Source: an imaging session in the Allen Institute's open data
# Slow to start, quick when running: layer 5 neurons of visual cortex, from cell body to dendrite

In a mouse that is sitting still, the large calcium signals of layer 5 neurons in visual cortex come late. A moving pattern appears, and the response often takes a second to reach half its height. Neurons that the pattern does not suit first become quieter. Yet the delay is adjustable. When this mouse ran, the response reached half height in 0.3 seconds. When an orientation was shown twice in a row, the neurons started the second response ahead, where adaptation would have predicted a weaker one.

The session also offers an unusual view of the neurons themselves. Half of the eight imaging planes lay above the labelled cell bodies and cut through their dendrites, so dozens of neurons could be watched at several heights at once.

## The neurons and the experiment

Layer 5 pyramidal neurons carry much of the output of the cortex, to other cortical areas, the striatum and the midbrain. Each sends an apical dendrite, the trunk, up towards the surface, where it branches and collects long-range input. Spikes from the cell body travel back up the trunk, and rapid bursts of them can trigger large dendritic calcium signals.

In this five-month-old male mouse, the Rbp4-Cre line placed the calcium indicator GCaMP6f in these neurons. Eight planes in primary visual cortex, each 400 µm wide and 155 to 330 µm deep, were imaged 9.5 times a second. The mouse had no task and was free to run on a disc. It watched gratings drift in eight directions for two seconds each, with one second of grey between them. Two kinds of block alternated. In one, contrast ranged from 5 to 80% at a drift rate of 1 cycle per second (Hz). In the other, drift rate ranged from 1 to 15 Hz at 80% contrast. A few trials were blank, and a six-minute grey period divided the session.

The cells were faint during the first quarter of an hour, so the results come from the remaining 48 minutes and 821 gratings, in one contrast block and two drift-rate blocks. The mouse ran for 8% of that time. An "event" below is a calcium transient at least five times the noise. In other work the indicator misses single spikes in these neurons, so events probably mark bursts, and a neuron without events may still be firing. Ranges in brackets are 95% confidence intervals. All measurements come from this one animal.

## Trunk and cell body mostly act together

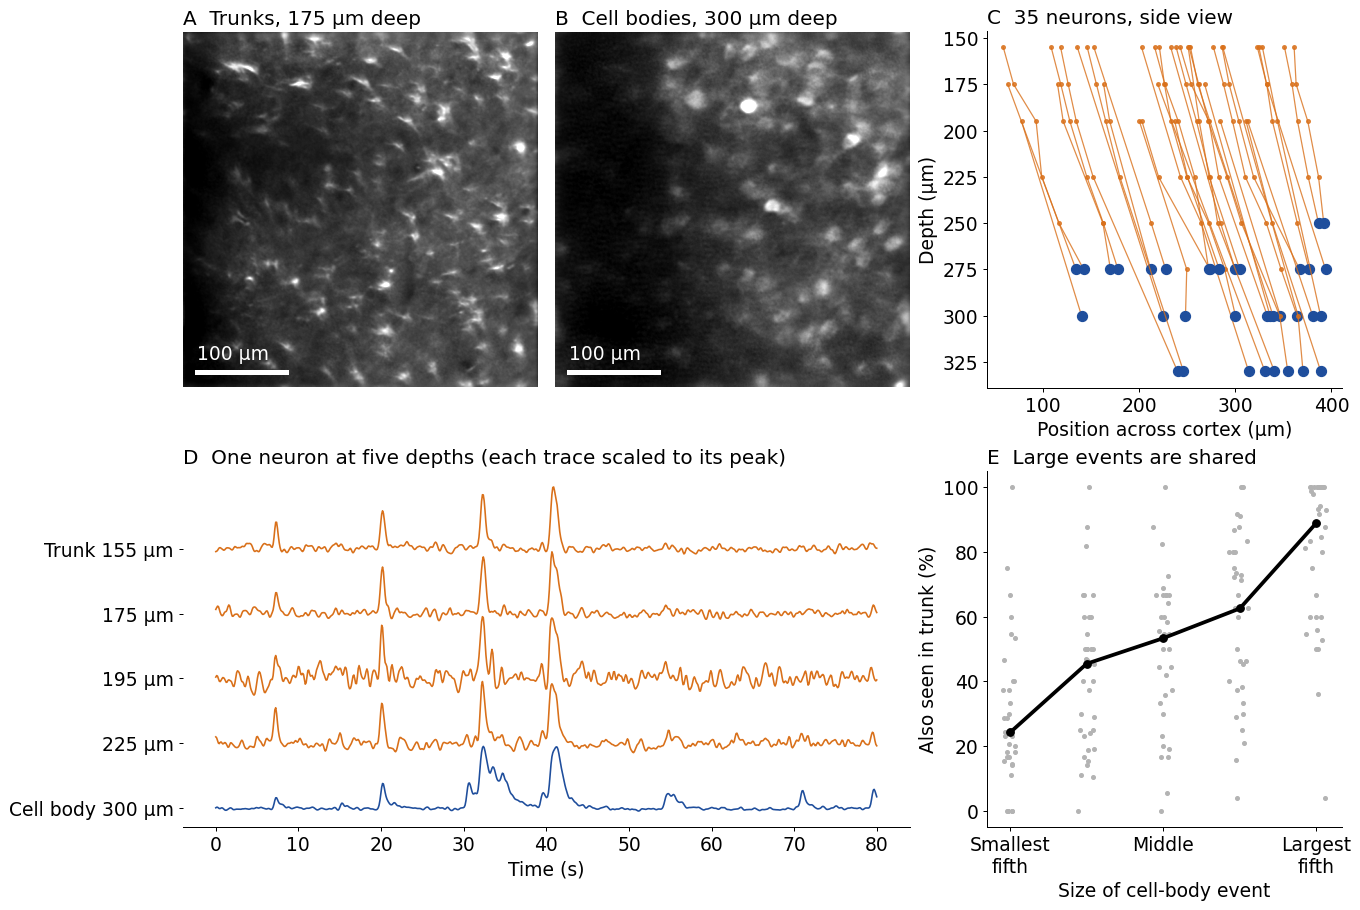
The upper planes show thin trunks and the lower planes round cell bodies (A, B). Profiles with shared activity line up along parallel, slanting paths, as expected of dendrites crossing tilted planes (C). Of the pairs lying on a common path, 58% were clearly correlated, against about 0.1% of pairs on well-separated paths. The 389 profiles in the images therefore belong to only about 200 neurons, of which 152 had at least ten events. In 35 of them, both the cell body and a stretch of trunk about 135 µm away were active enough to compare.

Large events spanned the whole distance (D). The trunk signal was briefer, falling to half in 0.24 seconds against 0.39 in the cell body, and it was the faster of the two in 34 of 35 neurons. A thin process has more membrane for its volume and probably clears calcium sooner.

Of 875 strong trunk events, 85% also appeared in the cell body. Of 1,684 strong cell-body events, only 61% appeared in the trunk. Over half of that gap arises because cell bodies give clearer signals: at equal noise, the shares were about 84% and 74%. In the typical neuron the trunk showed 89% of the largest fifth of cell-body events and only a minority of the smallest fifth (E). Much of that slope also reflects small signals sinking into noise, since mid-sized events were only about 10% weaker in the trunk than strict proportion predicts.

Some neurons nevertheless seemed to have real failures. In the one pictured, 64 of 139 strong cell-body events left the upper trunk nearly flat. Of those that occurred during gratings, 54 of 56 came at the neuron's own preferred orientation, which makes a stray neighbour an unlikely source.

Evidence for a trunk acting alone was weak. Where such events recurred, about half coincided with activity in one particular neighbouring cell, against about 10% by chance. Many were probably a second trunk passing close by.

Francioni, Padamsey and Rochefort (2019, eLife) found an imbalance in the same direction. Nearly all dendritic events in these neurons reached the cell body, while events became 14% rarer from cell body to nearby trunk and about 40% rarer by the farthest branches. Their slice experiments suggest the reason: slow trains of spikes die out along the trunk, and fast bursts carry through. The fine branches near the surface were not imaged here and could behave differently.

## Unreliable neurons carry a precise message

The median active neuron produced 0.7 events a minute, and an average grating was accompanied by events in 4% of the neurons. Even so, 87 of the 152 (57%) were tuned to the angle of the grating. Their tuning was narrow, with almost no response 45° away from the best direction. They cared more about the orientation of the bars than about which way they moved: the opposite direction typically gave 72% of the best response.

Single neurons were unreliable. The median tuned neuron produced an event on only 13% of the slow, clearly visible gratings moving in its best direction. Together, however, the neurons' calcium signals identified which of four orientations was on the screen on 96% of held-out trials, where chance is 25%. They still reached 81% at the faintest contrast of 5%. Events alone gave 86%, and signals too small to count as events gave 85%. The selectivity is thus present in weak activity as well as in large bursts, and probably comes largely from the neurons' inputs.

Preference was not shared with neighbours. Different neurons whose paths ran within 30 µm of each other differed in preferred orientation by 43° on average, close to the 45° expected by chance. In 25 tuned neurons, trunk and cell body differed by a median of about 11°, though some agreement is expected because shared activity is what paired them. Very similar neighbours could have been mistaken for one neuron, so some weak clustering remains possible.

## At rest, responses build for two seconds

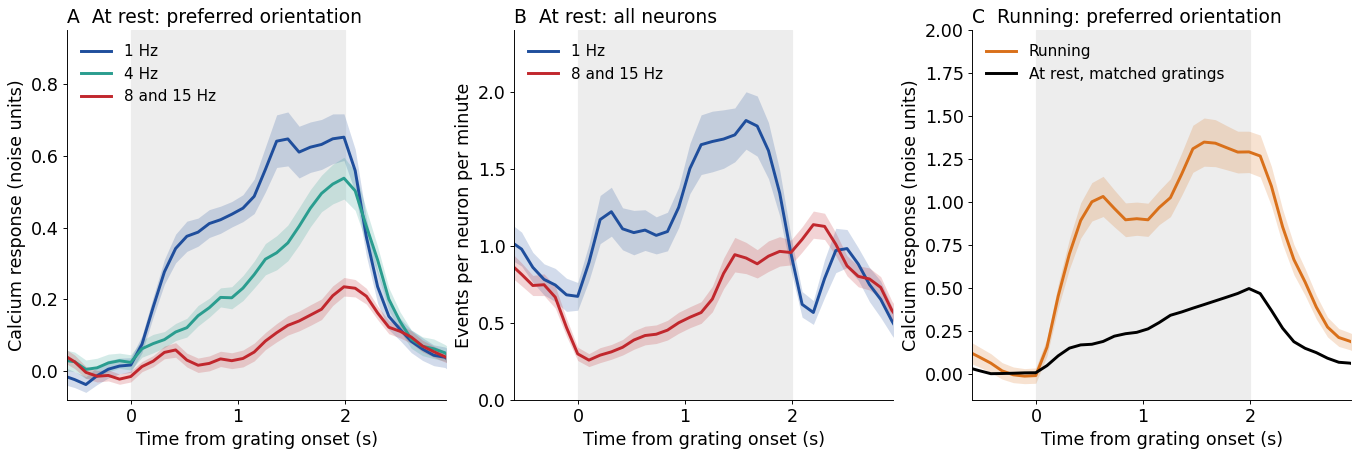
With the mouse still, the response to the preferred orientation kept growing until late in the grating (A; grey marks the grating). It was larger near the end than near the start in 69 of the 87 tuned neurons.

Only strong, slow gratings produced a prompt rise. At 80% contrast and 1 Hz, the response reached half its peak in 0.2 to 0.5 seconds, depending on the block of trials. At 2 Hz it took 0.7 seconds and at 4 Hz 1.2 seconds. Lowering the contrast of a 1 Hz grating to between 10 and 40% delayed the half-way point to between 0.7 and 1.0 seconds. Contrast had a surprisingly modest effect on size, with 10% contrast giving 59% of the response to 80%.

A slow indicator can turn steady firing into a ramp, but that is unlikely to be the whole explanation. New events themselves became more frequent. At 4 Hz the population produced 0.58 events per neuron per minute in the first second and 1.40 in the final second. The trunks, which clear their calcium within a fraction of a second, also doubled their signal from early to late.

One plausible mechanism is that inhibition dominates when a grating appears and then weakens, while excitation among similarly tuned neurons accumulates. The neurons would then cross their burst threshold late, unless the drive is strong. The delay concerns large calcium signals, and first spikes may come much earlier. Indeed, the first half second of activity already identified the orientation on 72% of resting trials.

## Gratings first quieten the neurons they do not suit

At rest, gratings at 8 and 15 Hz halved the population's event rate, from 0.80 per neuron per minute just beforehand to 0.38 (0.30–0.45) in the first second (panel B above, where blurred event timing makes the dip seem to start early). That is also below the rate on blank trials, 0.66, and during the long grey period, 0.55. The rate recovered to 0.81 in the final second and reached 1.01 just after the grating vanished.

The suppression was not peculiar to fast motion. Among neurons that did not prefer the orientation on the screen, a strong 1 Hz grating cut the rate from 0.88 to 0.41 in the first second, and a fast grating from 0.74 to 0.24. The larger difference lay in the neurons that did prefer it. At 1 Hz their rate leapt about eightfold, which hid the dip in the population average. In the first second of a fast grating it barely changed.

Averaged over all directions, fast gratings significantly suppressed 17 neurons and excited only 2, while strong 1 Hz gratings suppressed 10 and excited 18. The 17 suppressed neurons were more than twice as active as the rest on a plain grey screen, so they had more activity to lose, and suppression in quieter neurons may have gone unseen.

Fast motion was still represented. The response at the preferred orientation shrank to a fifth of its 1 Hz size, but the population identified the orientation of 90% of the 15 Hz gratings. A reasonable guess is that any strong grating recruits broadly tuned inhibition, and that fast motion supplies too little excitation to overcome it at first. No inhibitory neurons were recorded, and a withdrawal of excitation would look the same.

## Running shortens the wait

Running changed the timing of the response as well as its size (panel C above). On 59 running trials, spread over 17 bouts, the response to the preferred orientation was 3.4 times (2.8–4.2) that on resting trials of the same contrast, drift rate and block. It reached half its peak in 0.30 seconds (0.26–0.38) instead of 0.97 (0.83–1.06), about as fast as the indicator can follow a sustained response.

The gain was greatest at the start. Across all neurons, running multiplied the event rate by 6.0 in the first half second of a grating, by 2.4 in the final second and by about 2 between gratings. Overall, 72 neurons were significantly more active during running and 6 less active. The population returned to its resting rate within about three seconds of the mouse stopping.

Movement of the brain is an unlikely cause. The enlarged response was locked to the grating and remained selective for orientation, and downward jumps in fluorescence, which movement should also produce, were almost absent. Running did not detectably alter the link between cell body and trunk either. For a cell-body event of a given size, any change in the trunk signal was smaller than about 15%.

Running is known to recruit VIP interneurons, which inhibit the somatostatin interneurons that restrain pyramidal cells (see Millman and colleagues, 2020, eLife). Such a release, together with stronger thalamic drive, could let the first wave of visual input trigger bursts, although with large gratings running can boost somatostatin cells too (Dipoppa and colleagues, 2018, Neuron). Horrocks, Rodrigues and Saleem (2024, Nature Communications) also found that tuning emerges faster during locomotion. Their resting neurons, however, gave transient spiking responses, unlike the slow ramps here. An early volley of single spikes that is invisible to the indicator could reconcile the two. Running cannot be separated from general arousal in this session.

## A repeated orientation gets a head start

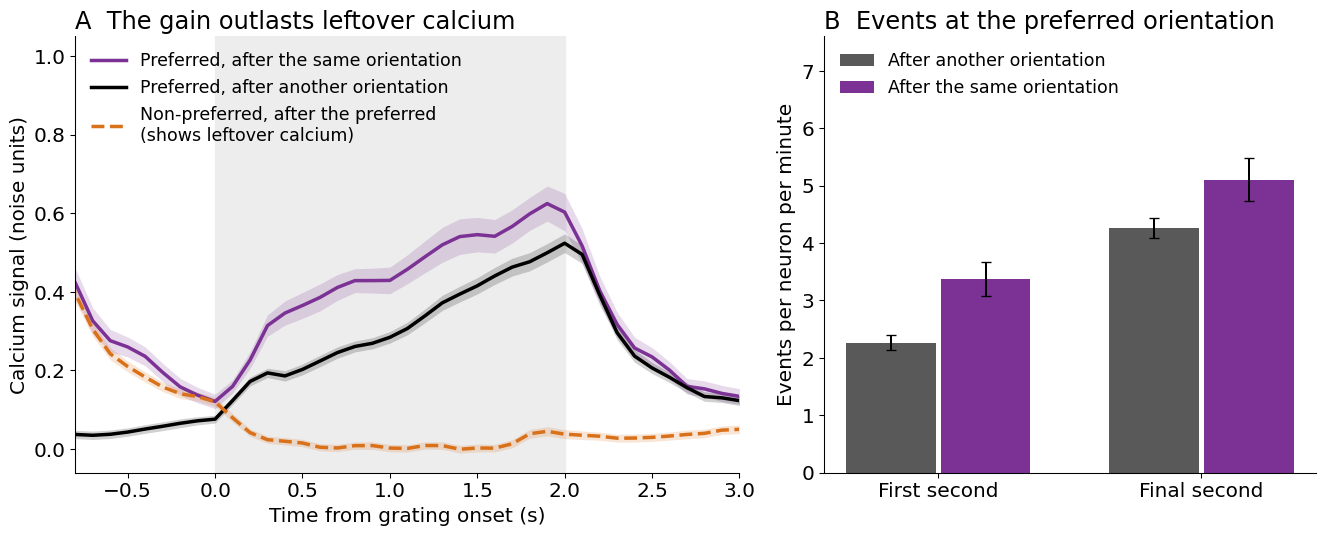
Repeating a stimulus usually weakens cortical responses. These neurons did the opposite (A, B; bands and error bars show standard errors). In the resting mouse, 164 gratings happened to follow one of the same orientation. Neurons preferring that orientation produced 1.45 times (1.20–1.71) as many events in the first second as they did after other orientations. In the final second the ratio was smaller, about 1.2 (1.0–1.4). Repetition helped most at the start, but the calcium signal stayed ahead until the grating ended.

The early effect appeared in all three blocks of trials, at ratios of 1.3 to 1.9. It survived a reversal of the direction of motion, at 1.32. It was no longer reliable when the match lay two gratings back, which suggests a memory of a few seconds. A match to the following grating, which cannot have any influence, gave 1.02.

Leftover calcium is the obvious rival, because the neurons began a repeated grating slightly brighter. Had that excess persisted, it could have explained most of the gain. But when a preferred grating was followed by a non-preferred one, the leftover faded within about half a second (A, dashed line). With this fading remainder allowed for, the repeated response was still 1.5 times (1.3–1.8) as large in the first second and 1.3 times (1.1–1.5) in the final second. The early advantage in events was also intact, at 1.43, in neurons that had produced no event on the previous trial and were back at baseline. The effect is probably real, though it emerged from exploring this one session and needs repeating.

A neuron thus seems not to need a large burst of its own to be primed. The trace could lie in its synapses, in a lingering depolarisation or in the surrounding network. Funayama and colleagues (2015, PLoS Biology) described a candidate in layer 2/3 of mouse visual cortex: a flashed grating leaves a late depolarisation lasting about two seconds, which enhances responses to the same orientation. It is tempting to guess that the slow build-up and the head start are one process, part of which survives the second of grey.

## Four neurons that go their own way

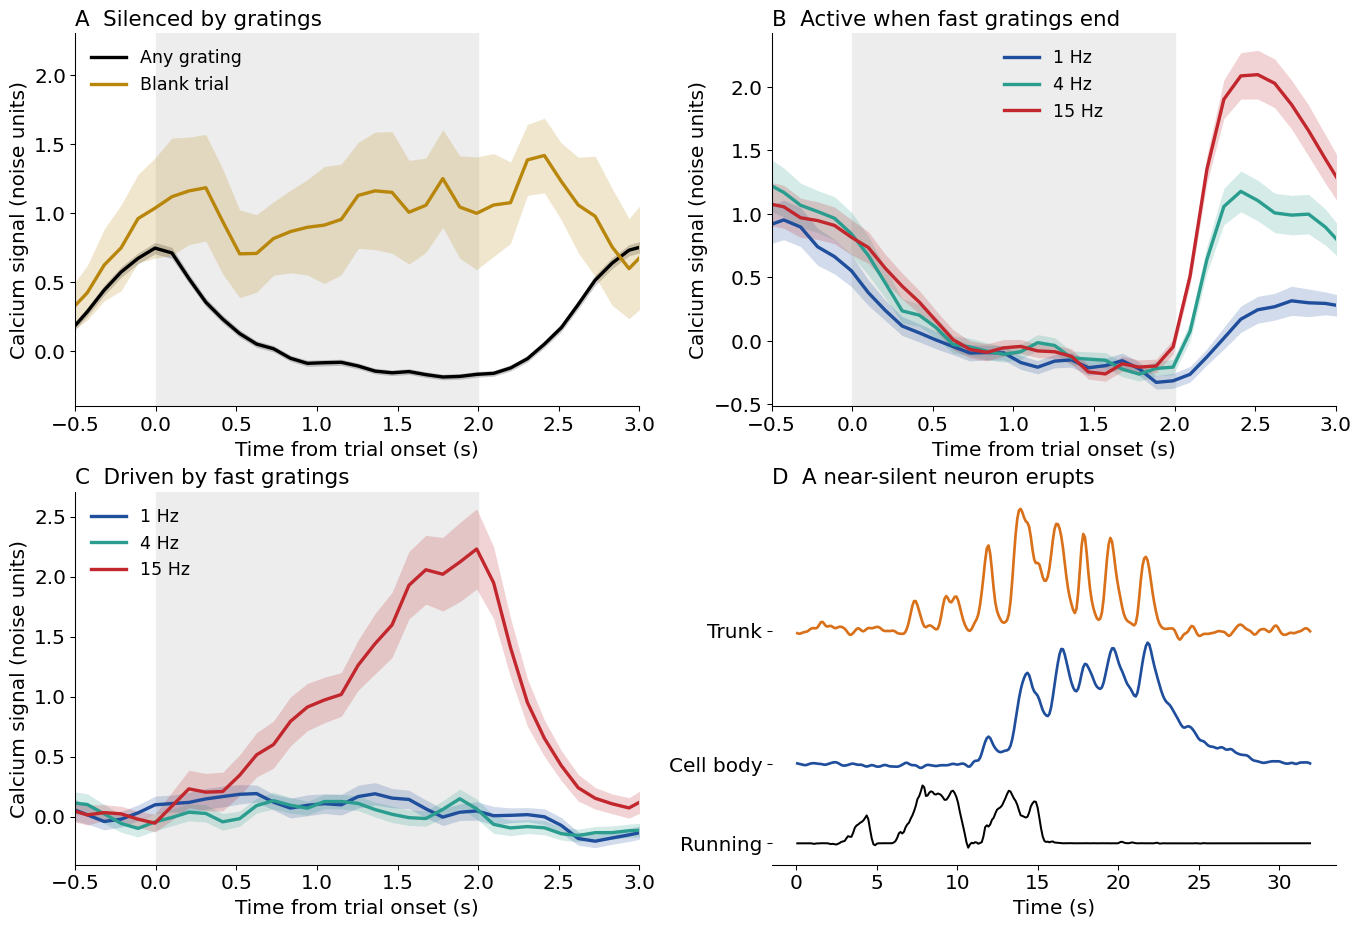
One neuron was active almost only when the screen was empty (A). It produced events during 3 of 821 gratings but on 5 of 19 blank trials. Its events typically resumed 0.6 seconds after a grating ended, so its signal peaked just as the next one arrived. This resembles anticipation, but it stayed active when no grating came, and also during the long grey period. Slow release from inhibition is the simpler explanation.

A second neuron marked the end of fast motion (B). It produced an event after about a third of 15 Hz gratings and 5% of 1 Hz gratings, about 0.2 seconds after they disappeared. It had no events in six minutes of grey, so an empty screen was not enough. It behaves like a cell rebounding from inhibition, perhaps because faster gratings inhibit it more.

A third was driven by the very stimuli that excited the population least (C). It produced events during 35% of 15 Hz gratings, against 3% at 4 Hz and 9% at 1 Hz, and it accepted fast motion in most directions. It may draw on a different, faster stream of input. Even this neuron built up over the full two seconds.

The cell body of the fourth was nearly silent except for three episodes, which included the largest signal, relative to noise, in the session (D). In the longest, six large surges passed through cell body and trunk at intervals of 1.7 to 2.2 seconds, out of step with the three-second rhythm of the gratings. They began during a run and continued for six seconds after it. The second episode also began during running, and the third at rest. Repeated dendritic calcium plateaus could produce this pattern, but so might an unhealthy cell.

## How far this reaches

These neurons are assigned to layer 5 by their genetic label and their long trunks. Their cell bodies lay at nominal depths of about 250 to 330 µm, which is shallow for that layer, so they probably represent its upper edge. Their projection targets are unknown. The event rate for an identical grating rose about threefold over the full hour as the cells became more visible, so absolute rates are less trustworthy than comparisons between interleaved trials.

Within those limits, the session suggests that orientation determines which of these neurons burst and which are briefly quietened, while contrast, speed, running and the preceding grating determine how strongly and how soon they respond. When a large burst comes, the trunk usually takes part.

